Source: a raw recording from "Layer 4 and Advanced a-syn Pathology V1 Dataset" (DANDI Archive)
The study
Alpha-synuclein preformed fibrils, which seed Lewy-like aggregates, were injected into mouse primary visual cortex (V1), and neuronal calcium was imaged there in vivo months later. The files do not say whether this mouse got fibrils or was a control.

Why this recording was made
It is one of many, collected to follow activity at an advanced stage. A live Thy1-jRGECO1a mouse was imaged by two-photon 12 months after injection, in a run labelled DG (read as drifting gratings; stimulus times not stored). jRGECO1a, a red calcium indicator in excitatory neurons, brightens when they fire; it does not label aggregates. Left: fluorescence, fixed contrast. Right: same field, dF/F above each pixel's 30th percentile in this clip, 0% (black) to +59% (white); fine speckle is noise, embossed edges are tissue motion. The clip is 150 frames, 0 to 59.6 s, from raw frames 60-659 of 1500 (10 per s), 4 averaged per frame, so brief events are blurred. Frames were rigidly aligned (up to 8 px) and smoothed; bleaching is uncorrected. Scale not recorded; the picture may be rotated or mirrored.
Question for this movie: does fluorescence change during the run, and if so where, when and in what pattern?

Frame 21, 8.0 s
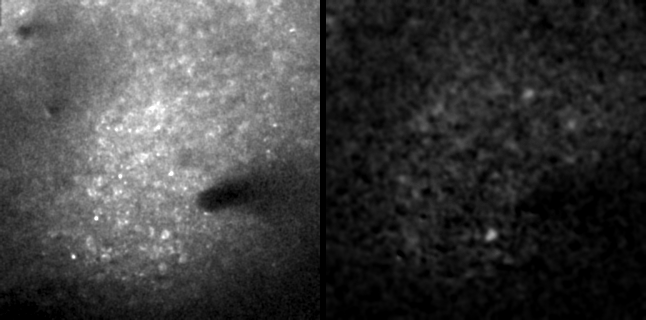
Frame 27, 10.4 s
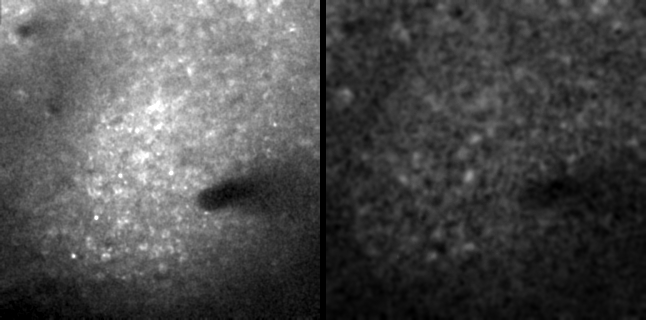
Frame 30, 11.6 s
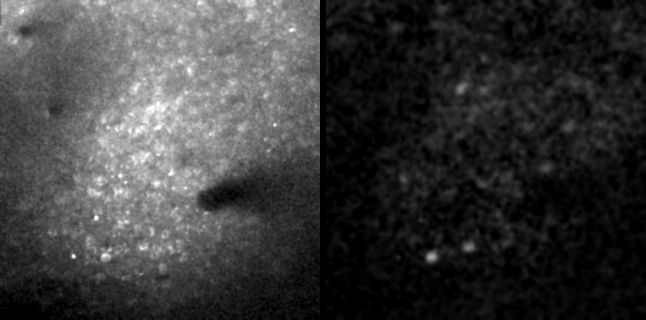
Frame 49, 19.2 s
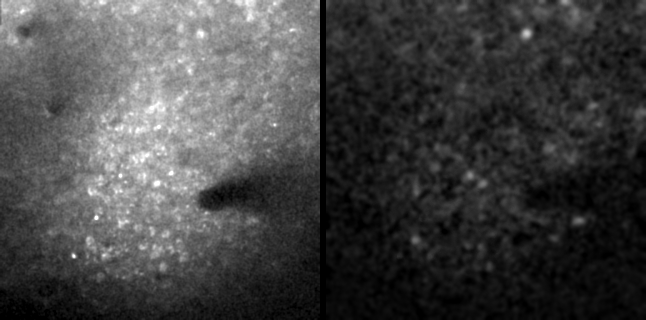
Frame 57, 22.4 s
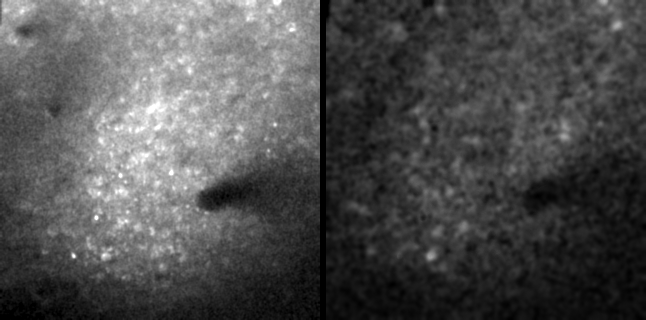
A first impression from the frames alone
Separated cells fire at nearly the same phase of the putative 4 s cycle while skipping many cycles. The elongated structure is up near 6.8, 11.2, 15.2, 27.2, 47.2 and 55.2 s, about 2.8 to 3.2 s into each 4 s block. The round cell peaks near 7.2, 14.4, 19.2, 26.8, 47.2 and 59.2 s, at 2.4 to 3.2 s. A third site just below the central body is visible at 10.4, 18.4, 30.4 and 50.4 s, with gaps of 8, 12 and 20 s. Quantised gaps with skipped cycles are what tuned neurons would show if gratings changed from trial to trial. This offers a stimulus-based explanation for the co-active set the notes treat as an ensemble. It is inference from hand-picked times, and the third site was seen only in the supplied frames.

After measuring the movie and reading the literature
Visual cortex cells follow a four-second stimulus rhythm
Three separate sites in a mouse's visual cortex brighten at nearly the same moment of a regular four-second cycle that recurs in three of four other visual-stimulus recordings but not in the one recording without a stimulus, so they are probably answering the stimulus, though they skip far fewer cycles than first thought.

What could not be tested comes first. Stimulus times and directions are not stored, so neither alignment to gratings nor tuning can be measured.

The reader proposed that separated cells share a phase of a 4-s cycle while skipping many cycles, and that changing gratings explain this. The shared phase holds for all three named sites. The elongated structure peaks at 3.17 s of the cycle, the round cell at 2.96 s and the third site at 2.74 s. The skipping is overstated: the elongated structure brightens in eleven of eleven cycles from 4 to 48 s, the round cell in ten of fifteen, the third site in about eleven of fifteen, often weakly. A stricter automatic threshold over all locked sites gives lower hit rates, 17-67%, so some skipping is real.

Among forty automatically picked sites, seventeen lock at 4.0 s, against a shuffled 95% level of three, and at most two at any control period. Three of four other stimulus movies repeat this (20, 23 and 13 of 40). The fourth, 582, does not do so clearly. The only spontaneous movie has none, but it is one run from another mouse and month. I infer a repeating visual trial of 4 s.

Two phase groups about half a cycle apart occur in 572, 571 and 656 and survive in raw traces. In 513 the second group is created by dividing by a rhythmic surround. Grating and blank halves, or ON and OFF preference, would produce such groups; this is untested. Phases counted from the first raw frame agree better across runs than phases counted from clip start, but not significantly (p=0.084).

Averaging four frames and smoothing over neighbours blurs events and widens their apparent overlap by about a frame, but cannot create a 4-s period: the spontaneous movie had the same processing. Rigid alignment leaves small motion, yet static bright puncta show little modulation. A 60-s excerpt limits the search for repeated directions.

The co-active set needs no intrinsic ensemble. Direction tuning remains possible but unsupported: amplitudes of the three sites are not significantly correlated and no repeating order appears. After subtracting each cell's mean cycle, in-phase pairs stay correlated in 572, 656 and (two pairs) 582, not in 571 or 513. Shared tuning or arousal could do this.

The record gives no result, and no source paper was found. Trial-locked grating responses in V1 of this reporter line are published (PMC6181368). What is left is the likely trial length of these recordings. Nothing here bears on alpha-synuclein.

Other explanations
1. Intrinsic ensemble or slow oscillation as the main cause, ~5%. For: in-phase pairs keep residual correlation after subtracting each cell's mean cycle in 572 (0.126 vs null95 0.047), 656 (0.091 vs 0.033) and 582 (0.519 vs 0.251, only 2 pairs); not in 571 (0.031 vs 0.034) or 513 (0.003 vs 0.052). Against: same exact period in three mice, absent from the spontaneous run. Shared tuning or arousal also gives such residuals.
2. Monitor light leak or neuropil spill, ~3% for the three sites. For: the surround has a 4-s rhythm of 2.5% in 572 and 4.5% in 513; vessel and dark corner vary by 1-3 raw units. Against: the three sites modulate 7-11% raw and still 6.5-10% after normalisation, and other sites peak half a cycle away. In 513 this rival explains part of the locking.
3. Stimulus-locked tissue motion, ~2%. Against: static bright puncta modulate 0.4-1.7%; the motion episode was excluded.
4. Chance or picked times: rejected (17 of 40 vs null95 3).
5. Aggregate pathology: untestable; injection status unknown and the indicator does not label aggregates.

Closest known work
Nearest: PMC6181368 (opened in passages). Thy1-jRGECO1a mice, V1 layer 2/3, gratings in eight directions; its Fig. 3 caption describes single-trial tuned responses of single neurons. Same: reporter line, area, stimulus class. Different: no fibril injection, known stimulus times, anaesthetised, 1-Hz modulation. What is left as new: only the likely 4-s trial length of this undocumented dataset.
PMC8643497 (opened in passages): a-syn fibril seeding and raised pairwise correlation during whisking. Same: fibril model and synchrony question. Different: somatosensory cortex, intrastriatal injection, no gratings.
PMC7092962 (opened by keyword; the passage was not informative; abstract): about half of mouse V1 neurons respond to gratings.
PMC9072422 (abstract only): ON/OFF domains in mouse V1; a lead for the phase groups, not a test.

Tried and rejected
Cycle-lag similarity of population vectors, to find a repeating direction order: nothing consistent. Amplitude correlation of the three sites: not significant. Phase concentration on one phase: just above null in 572 only, below it in the other five. Alignment of runs to raw frame 0: p=0.084, not significant. A two-group reading of 513: rejected, made by surround normalisation. Following the same cells in 571 or 582: fields differ. Hit rates with one threshold (0.17-0.67 in 572) favour skipping more than the cycle table does, but the noise estimate behind the threshold is crude. Deconvolution and 10-per-second traces were impossible.

